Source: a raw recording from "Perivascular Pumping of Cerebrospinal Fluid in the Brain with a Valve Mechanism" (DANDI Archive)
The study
The authors imaged penetrating branches of the middle cerebral artery in living mice by two-photon microscopy, at depths of 0 and 100 µm, while stimulating the whiskers with air puffs. They ask how arterial wall motion could move cerebrospinal fluid along the spaces around these vessels.

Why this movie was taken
It is one of many recordings collected to study functional hyperemia, the blood-flow response to neural activity; it was not chosen for what it shows. The mouse is a living female C57BL/6JRj, 80 days old. The plane is the upper one (0 µm) in cerebral cortex. FITC dye in the blood makes vessel lumens bright, so their width reports vessel diameter; the wall and surrounding fluid are not labelled. The single grayscale panel shows the penetrating artery in cross-section, the round profile near the centre, with other vessels around it. Baseline is 0 to 30 s, air puffs 30 to 60 s (protocol timing), no stimulus 60 to 89 s. Each of 178 frames averages 57 raw frames (0.5 s), so heartbeat pulsation is not resolved. Contrast is fixed; motion and bleaching are uncorrected. Comb-like edges are a scan artefact. Scale is not recorded, and the view may be rotated or mirrored.

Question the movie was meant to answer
Does the artery's diameter change in relation to whisker stimulation, and if so, when and by how much?

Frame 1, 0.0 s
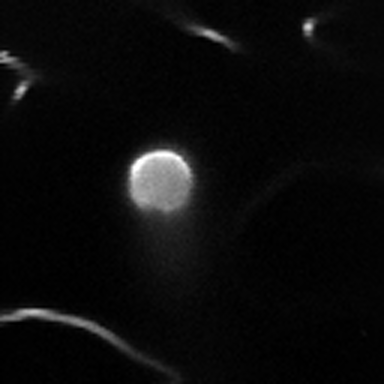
The penetrating artery carries blood from the brain surface down into the cortex, and its diameter is set by a balance between blood pressure and the tone of the smooth muscle ringing its endothelium. Outside that unlabelled muscle lies a fluid-filled perivascular space, bounded in the cortex by astrocyte endfeet, so any movement of the wall could displace cerebrospinal fluid. In other work, whisker stimulation excites barrel cortex neurons, and signals from neurons, endothelium and possibly astrocytes relax the muscle, widening arteries within a few seconds. The air puffs at 30 s will test whether this artery does so. Slow spontaneous vasomotion also changes diameter, so the baseline matters.

At the start, the artery is open and perfused, its FITC-filled lumen nearly circular and about one sixth of the field wide. Red cells exclude the dye, which probably explains the greyer core; the brighter crescent along one side may be a cell-poor plasma layer, or a wall tilted through the focal plane. The faint haze beside the lumen is probably the same vessel continuing out of focus rather than leaked dye. Much thinner neighbouring vessels, probably capillaries or small venules, also carry dye. One frame cannot show how much tone the muscle holds.

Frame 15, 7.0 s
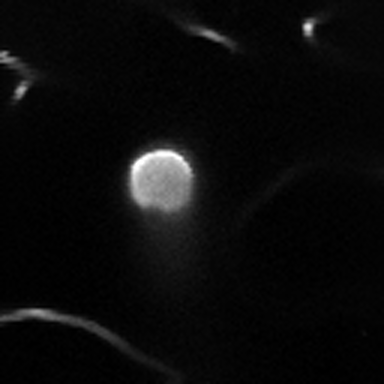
The artery is holding a steady diameter: over these first 7 s of baseline its lumen stays within about 1% of the same width, so smooth muscle tone and blood pressure are probably in balance. No slow vasomotion is visible yet, but one cycle in other mouse cortex often lasts about 10 s, so this stretch is too short to rule it out. The whole lumen shifts sideways very slightly without widening, which is more likely small tissue movement than a change in tone.

The long thin vessel beside the artery suddenly takes on blood cells. Its FITC signal is steady until 5.5 s, drops by about a quarter within half a second, and by 7 s is more than a third lower and uneven along the vessel. Red cells displace dyed plasma, so a train of cells entering a stretch that held few before is the likeliest cause. The thin vessel on the opposite side also fades a little near 6.5 to 7 s, but the branched vessel and the artery do not, so a field-wide focus shift is unlikely. The dimming is not evidence of constriction.

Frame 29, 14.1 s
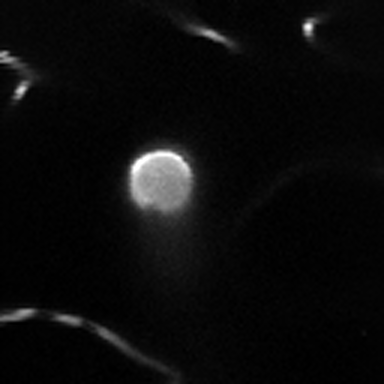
The artery keeps its resting tone: through 14 s its lumen stays within about 1% of its starting width. The baseline now spans more than one typical 10 s vasomotion cycle, so any slow oscillation in this stretch is very weak.

The nearby thin vessel, probably a capillary, is carrying blood cells unevenly. Dye-poor gaps interrupt its plasma near the bend at 9.6 s and farther along at 10.6 to 11.6 s. The column is nearly continuous at 13.1 s, then two gaps appear at 14.1 s. Fast cells would blur out in a 0.5 s average, so these cells, or clusters of them, are slow or briefly stalled; a leukocyte could also leave such a gap. Two gaps keep their spacing as they move away from the bend between 10.6 and 11.1 s, by about a quarter of the artery's width, then stand still until 11.6 s. Flow is therefore probably directed away from the bend here, although cells that move farther than the gap spacing between frames cannot be followed. With the artery steady, this stop-and-go flow probably arises within the capillary network.

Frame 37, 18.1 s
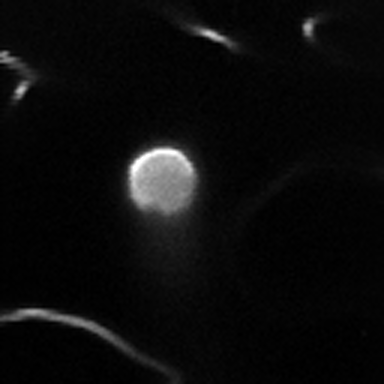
The artery has begun to widen about 12 s before the air puffs are due, so its smooth muscle is probably relaxing spontaneously. The lumen holds its width until 17.1 s, then gains about 3% by 17.6 s and 5% by 18.1 s. Both dimensions increase, and the plasma-rimmed flank and one lateral wall move outward much more than the other walls. The neighbouring vessels stay in place, so tissue drift does not explain it. Possible causes include slow vasomotion or unprompted whisking or arousal, none of which is recorded here. The event shows that later dilation need not be stimulus-driven.

The nearby capillary goes on carrying slow cells until the artery dilates. Two gaps advance away from the bend between 14.6 and 15.1 s, others interrupt the plasma at 16.1 and 17.1 s, and the column becomes continuous only at 17.6 to 18.1 s. Its FITC signal then matches that of the plasma segments between earlier gaps, so few red cells remain in it, rather than many passing too fast to resolve. The clearing finishes as the artery begins to widen; one coincidence cannot show that the two are linked.

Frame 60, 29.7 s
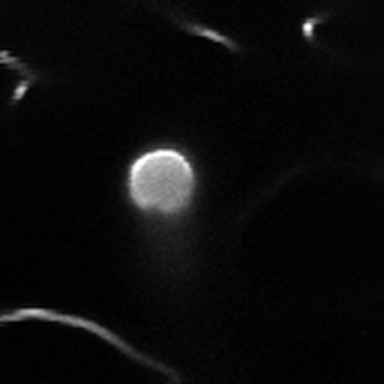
The artery regains tone before the air puffs: its smooth muscle probably contracts again, slowly ending the spontaneous dilation. The lumen peaks about 6% above its early resting width between 18.6 and 20.6 s, then narrows gradually, to about 3% by 25 s and 1.6% by 29.7 s. The muscle thus let go within about 1.5 s but took roughly 10 s to tighten. That lopsided course fits a brief dilating signal, such as an arousal or whisking episode, at least as well as smooth slow vasomotion, but one excursion cannot establish a rhythm. The plasma-rimmed flank and one lateral wall retreat most while the others barely move, perhaps because tissue restrains the wall unevenly. The neighbouring vessels show no matching change, making a focus shift less likely.

The nearby capillary keeps a continuous, bright dye column as the artery narrows, so its flow pattern does not visibly track this change. A stimulus response must now stand out from spontaneous changes of about 6%.

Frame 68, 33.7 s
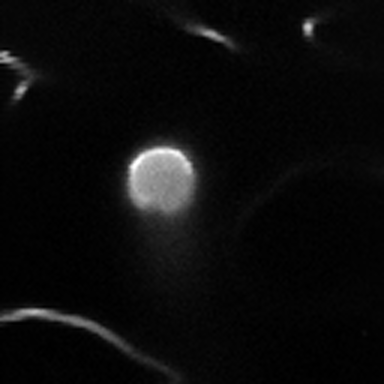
The artery stops regaining tone and starts to widen within about a second of the scheduled start of the air puffs, so its smooth muscle is probably relaxing again. The lumen is narrowest at 29.7 s, then widens slowly by about 2% through 32.7 s before speeding up: it is 3% wider at 33.2 s and nearly 5% wider at 33.7 s than just before the puffs. The flank with the bright plasma rim moves outward most, as in the spontaneous event, and the lateral walls spread a little, so this is not just a sideways shift.

The timing fits neurovascular coupling. Penetrating arterioles of awake mice mostly begin to dilate 1 to 3 s after whisker stimulation starts [PMC7758506], and in sedated mice within 0.5 to 1 s [PMC11369082]. The change is still no larger than the unprompted one at 18 s, so vasomotion or arousal, including a startle to the puffs, could also produce it. The nearby capillary keeps its bright, continuous dye column. Whether the dilation grows or persists during the puffs will be more telling.

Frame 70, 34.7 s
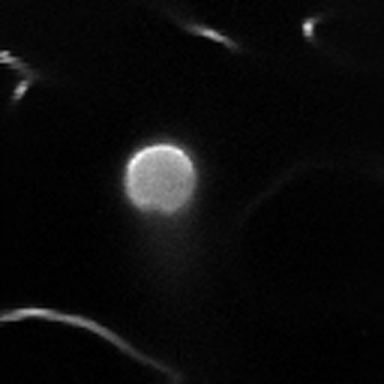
The artery dilates fastest about 4 s into the scheduled air puffs, so its smooth muscle is probably relaxing quickly under blood pressure. The lumen gains about another 4% between 33.7 and 34.7 s and is now about 10% wider than at early rest. This clearly exceeds the 6% spontaneous peak, so a stimulus response is favoured, though arousal or a startle to the puffs remains possible.

The plasma-rimmed flank and one lateral wall advance most, while the opposite flank barely moves. The lateral wall that moves most is not the one that led the spontaneous event, so the wall does not give way in the same place each time. The neighbouring vessels stay in position to within a small fraction of this wall movement, so drift of the tissue does not create the asymmetry. A 10% wider lumen has about 20% more cross-section, so if the outer wall follows, it should press on the perivascular fluid, which is unlabelled here.

The nearby capillary keeps a continuous dye column, with at most a slight dimming, so the widening is confined to the artery.

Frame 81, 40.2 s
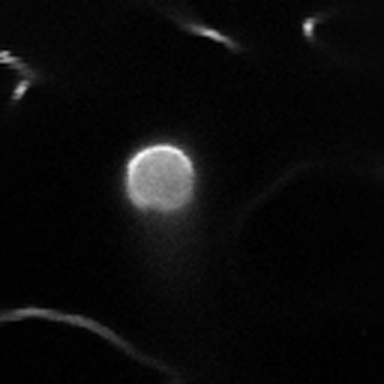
The artery reaches its widest, about 11% above early rest at 35.2 s, and only begins to regain tone near the end of this stretch. The lumen stays at least 10% wider through 38.2 s, so its smooth muscle probably remains relaxed for about 4 s, then narrows to about 9% by 40.2 s as it starts to contract. Narrowing in both dimensions argues against a simple sideways shift. An early peak followed by partial relaxation would suit neuronal responses that adapt during sustained whisker stimulation. A brief arousal or startle, or vasomotion, could also peak and fade, so persistence through the puffs remains unproven.

The nearby capillary abruptly fills with blood cells. Its FITC signal falls by about a third within half a second at 38.7 s, along most of its length, and stays low to 40.2 s without resolvable gaps. Many red cells passing too fast to resolve, perhaps delivered by the dilated arterial supply, could explain this. The other vessels stay bright, which makes a field-wide focus change unlikely, though a 4 s lag behind the dilation leaves the link uncertain.

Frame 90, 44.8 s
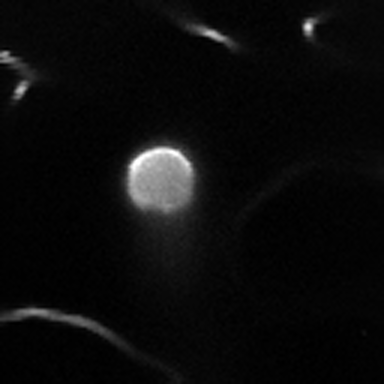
The artery regains tone steadily while the scheduled puffs continue: its smooth muscle probably contracts, undoing about half of the dilation by 44.8 s. The lumen narrows from about 9% above early rest at 40.2 s to 7% at 42.3 s and 5% at 44.8 s. The plasma-rimmed flank accounts for most of this, retreating inward with one lateral wall, while the opposite flank stays nearly still.

A peak near 35 s followed by a steady decline would suit an adapting neural drive, but fading arousal would look similar. The remaining widening is within the range of the spontaneous event, so it alone does not show a sustained response.

The nearby capillary keeps a dim, uneven but unbroken dye column, so it probably still carries many red cells at a speed too fast to resolve.

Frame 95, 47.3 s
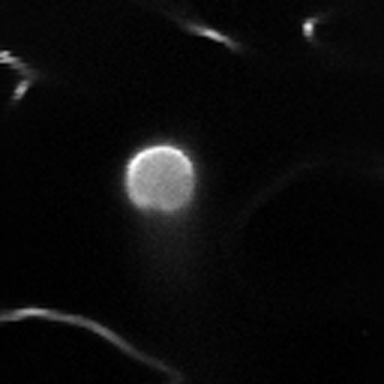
The artery dilates a second time about 16 to 17 s into the scheduled puffs, so its smooth muscle is probably relaxing afresh. The lumen stops narrowing near 45 s, still about 5% above early rest, then widens from 45.8 s to about 9% by 47.3 s, close to the first peak. The plasma-rimmed flank and the same lateral wall as in the first puff-period dilation move outward most while the opposite flank stays nearly still, so this is not a simple sideways shift.

The decline since 38 s was therefore not a return to rest. Continuing puffs may drive the muscle again after partial adaptation, or renewed arousal, whisking or vasomotion may add to a waning response; the timing does not separate these.

The nearby capillary regains much of its FITC signal along the descending stretch at 47.3 s, perhaps because a stretch of plasma with few red cells is passing.

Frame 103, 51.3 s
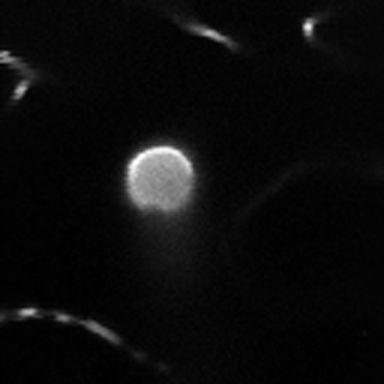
The artery completes its second dilation and then regains tone while the puffs are still scheduled. Its lumen peaks near 47.8 s at between 9 and 10% above early rest, then narrows to about 6% by 51.3 s, so the smooth muscle probably contracts again within seconds. A quick rise followed by a slower return repeats the course of the first puff-period dilation, which suits successive bursts of drive better than one steady level.

The nearby capillary slows until its cells can be seen, then runs backward. Its dim column breaks into short plasma segments at 49.3 s, and these barely move at 49.8 s. Between 49.8 and 51.3 s the same segments, with their spacing kept, slip back toward the bend by nearly half the artery's width. The pressure difference along this branch must therefore have fallen to almost nothing and briefly changed sign. A cell lodged downstream, or shifting pressure between connected branches, could do this; nothing here identifies which.

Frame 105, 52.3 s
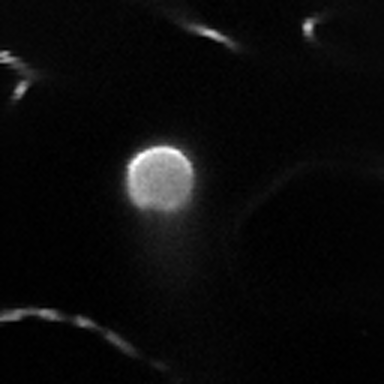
The nearby capillary is now moving blood slowly away from the bend, down the descending stretch. Three plasma segments keep their order and spacing as they advance together from 51.3 to 52.3 s, while another follows in behind them. They cover about a third of the artery's width in 1 s, with a slightly longer second step, which returns them to roughly where they lay at 50.3 s, before the last of the backward slip. If this artery is a few tens of micrometres wide, that is only around 10 µm/s, far below the several hundred or more common in mouse cortical capillaries. The intact gaps argue against fast cells only appearing slow at this frame rate.

The artery barely changes over this second, at about 6% above early rest, so its smooth muscle tone is probably almost steady. The turn from backward to forward flow therefore more likely reflects a local obstruction easing, perhaps a leukocyte moving on, or a pressure change elsewhere in the network.

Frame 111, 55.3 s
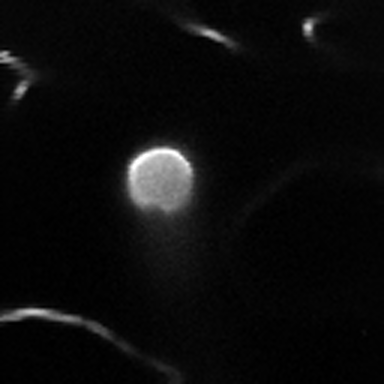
The nearby capillary's flow slows almost to a stop, then begins to creep again, so the forward movement near 52 s was not a lasting release. The same train of plasma segments advances by smaller and smaller steps, from about a quarter of the artery's width between 52.3 and 52.8 s to almost nothing between 54.3 and 54.8 s. Behind it, an unbroken plasma column extends past the bend, suggesting that few cells are entering. At 55.3 s the gaps are blurred rather than gone: a faint version of the pattern lies slightly farther on, so the halted cells have probably started moving within that half second. Repeated stopping fits a leukocyte or cell cluster lodging intermittently downstream, or fluctuating pressure between connected branches.

The artery keeps regaining tone about 25 s into the scheduled puffs. Its lumen narrows from about 6% to just under 4% above early rest, mostly through retreat of the plasma-rimmed flank. That is too gradual to explain the capillary's abrupt stops and starts.

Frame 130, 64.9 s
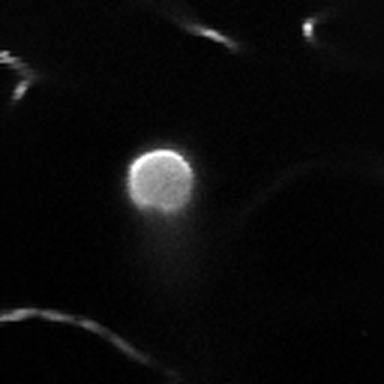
The artery regains a little more tone across the scheduled end of the air puffs, and its smooth muscle is probably returning toward its resting state. The lumen narrows slowly, from just under 4% above early rest at 55.3 s to about 2.5% near 60 s and under 2% at 64.9 s, mainly through retreat of the plasma-rimmed flank. Nothing abrupt happens after 60 s. Most of the dilation had already faded during the puffs, so this decline fits an adapted response, but equally waning arousal or vasomotion.

The nearby capillary shuttles the same train of cells back and forth. The train moves on by about a third of the artery's width until 56.3 s and stands almost still to 58.9 s. By 59.9 s it lies about two thirds of that width back toward the bend; it rests there, then returns to nearly its earlier place by 61.4 s and creeps a little farther by 62.9 s. At 64.9 s new gaps lie around the bend. Such to-and-fro motion means almost no net flow, and suggests that the pressures at the two ends of this branch nearly balance. It spans the puffs' end and the artery's smooth decline, so it still looks locally controlled.

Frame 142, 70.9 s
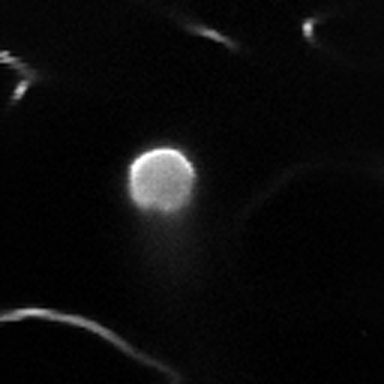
The artery stays near its resting diameter for most of this interval, so its smooth muscle has probably recovered its baseline tone after the scheduled puffs. The lumen is within about 1% of early rest from 66.5 through 70.4 s. At 70.9 s it is about 3% wider, mainly at the plasma-rimmed flank and one lateral wall, while the opposite flank stays still. The lateral wall that leads is the one that led the spontaneous event before the puffs. If it continues to grow, it would be a widening about 10 s after the puffs, closer to vasomotion or arousal than to a delayed response to them.

The nearby capillary leaves its stop-and-go state. Gaps still interrupt its plasma at 65.9 s, have mostly filled by 66.9 s, and the dye column is continuous and bright from 67.4 s onward. Its signal now equals that of the plasma segments between earlier gaps, so few red cells are present; many cells passing too fast to resolve would have left it dimmer. The clearing precedes any arterial widening, which again suggests local control within the capillary network.

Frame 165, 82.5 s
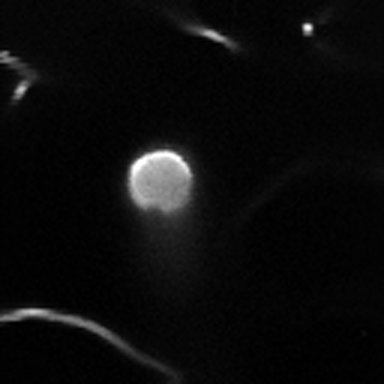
The artery's late widening proves short-lived, and its smooth muscle probably regains tone. The lumen peaks at between 4 and 5% above early rest near 72 s, stays close to 4% until 74.4 s, then narrows gradually to reach rest by about 81 s and just under it at 82.5 s. The quick rise and slow return resemble the spontaneous event before the puffs, and the same two walls lead. With no puffs scheduled, this looks more like weak vasomotion or a change in arousal than a delayed stimulus response.

The small vessel beyond the artery loses its hooked outline abruptly, between about 80 and 81 s, while its bright body and the vessels around it stay in place. A blood cell lodged in that short segment, excluding the dye, explains this better than a focus shift, which should dim neighbours too; the artery's smooth narrowing is therefore probably real.

The nearby capillary keeps a continuous bright dye column with no visible gaps, so stop-and-go flow has not resumed. Its steady column through the artery's narrowing again shows no link between the two.

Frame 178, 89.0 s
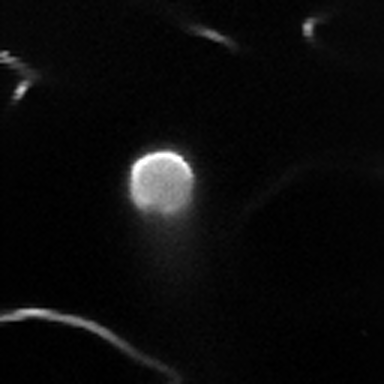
The artery ends the recording at its resting tone. Its lumen drifts to nearly 2% under early rest between about 85 and 87 s and is back within 1% by 89.0 s, so its smooth muscle has probably changed little. In the last few seconds the plasma-rimmed and opposite flanks move the same way by 2 to 3% of the artery's width, which is displacement rather than a change in tone. The small vessel beyond the artery abruptly regains its hooked outline at 84.5 s, as if a lodged blood cell had moved on.

The nearby capillary keeps a continuous bright dye column, with no return of resolvable stop-and-go flow.

Across the recording, the artery's largest dilation, about 11%, began slowly within a second or so of the scheduled puffs, accelerated near 33 s and peaked at 35 to 38 s. A second, of between 9 and 10%, peaked near 48 s, and most of both had faded before the puffs ended. This favours a stimulus response that waxes and wanes, but unprompted widenings of 6% and nearly 5% in a single trial leave arousal or vasomotion possible. Any displacement of perivascular fluid remains inferred, since that fluid is unlabelled.

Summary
The penetrating artery carries blood from the brain surface into the cortex, and its width reflects smooth muscle tone working against blood pressure. In other work, neural activity relaxes this muscle to raise local flow. Here the artery held its width within about 1% until 17 s, widened unprompted by about 6%, and returned slowly to 1.6% above early rest by 29.7 s. It began to widen again within a second or so of the scheduled puffs, accelerated near 33 s, and peaked at about 11% from 35 to 38 s. It narrowed to 5% by 45 s, dilated a second time to between 9 and 10% at 48 s, and was under 2% by 64.9 s. A last widening of between 4 and 5% at 72 s was gone by about 81 s. Each dilation rose within seconds and faded over about 10 s or more. The perivascular fluid is unlabelled, so its displacement remains inferred.

The nearby thin vessel, probably a capillary, alternated between a bright column with few red cells and periods filled with them (about 6 to 17 s and 39 to 66 s), with no consistent link to arterial diameter.

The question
The movie answers partly. The artery changes diameter during the scheduled puffs: it turns from narrowing to widening at about 30 s, is nearly 5% wider than just before the puffs at 33.7 s, and is about 11% above early rest at 35.2 s, the recording's largest dilation. It falls to 5% at 45 s, rises again to between 9 and 10% at 47.8 s, and is just under 4% at 55.3 s and about 2.5% at 60 s. This favours a stimulus response with a repeated, partly adapting time course. The onset matches that of penetrating arterioles in awake mice, mostly 1 to 3 s after whisker stimulation begins [PMC7758506]. Four other recordings from this study, two from the same mouse, also show a rapid dilation starting at about 32 to 33 s and at least one more between 45 and 56 s, which makes chance vasomotion at 33 s unlikely. The cause is still not settled, because this artery also widened at 17.6 s and 71 s without puffs, and whisking and arousal, including a startle to the puffs, were not recorded. Changes of about 1% are within measurement noise.

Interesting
1. The capillary does not simply stall: it shuttles one train of cells back and forth. The train slips toward the bend at 49.8 to 51.3 s, advances to 54.8 s, stands still at 56.3 to 58.9 s, lies farther back at 59.9 s and returns by 61.4 s. A leukocyte lodging downstream, or nearly balanced pressure between branches, could cause this. I am confident of the reversals, but not of the cause. Fast line scans with labelled leukocytes, here and in connected branches, would test it.

2. The artery's wall moves unevenly. The plasma-rimmed flank moves most, while the opposite flank barely moves (compare 29.7 and 35.2 s). One lateral wall leads in the unprompted dilations (18 and 71 s), and the other in those during the puffs (35 and 48 s). Tissue restraint, or muscle relaxing unevenly around the ring, could make perivascular displacement one-sided. I am fairly sure of the asymmetry, because neighbouring vessels hardly move, but vessel tilt could contribute. Labelling the wall and perivascular fluid in motion-corrected volumes would test it.

3. The bright rim stays on one flank throughout, opposite a small notch in the lumen. The rim could be an off-centre cell-poor plasma layer, and the notch an endothelial nucleus or branch point. I am sure they persist, but a tilted vessel could explain both. A depth stack with labelled red cells and endothelial nuclei would separate these.

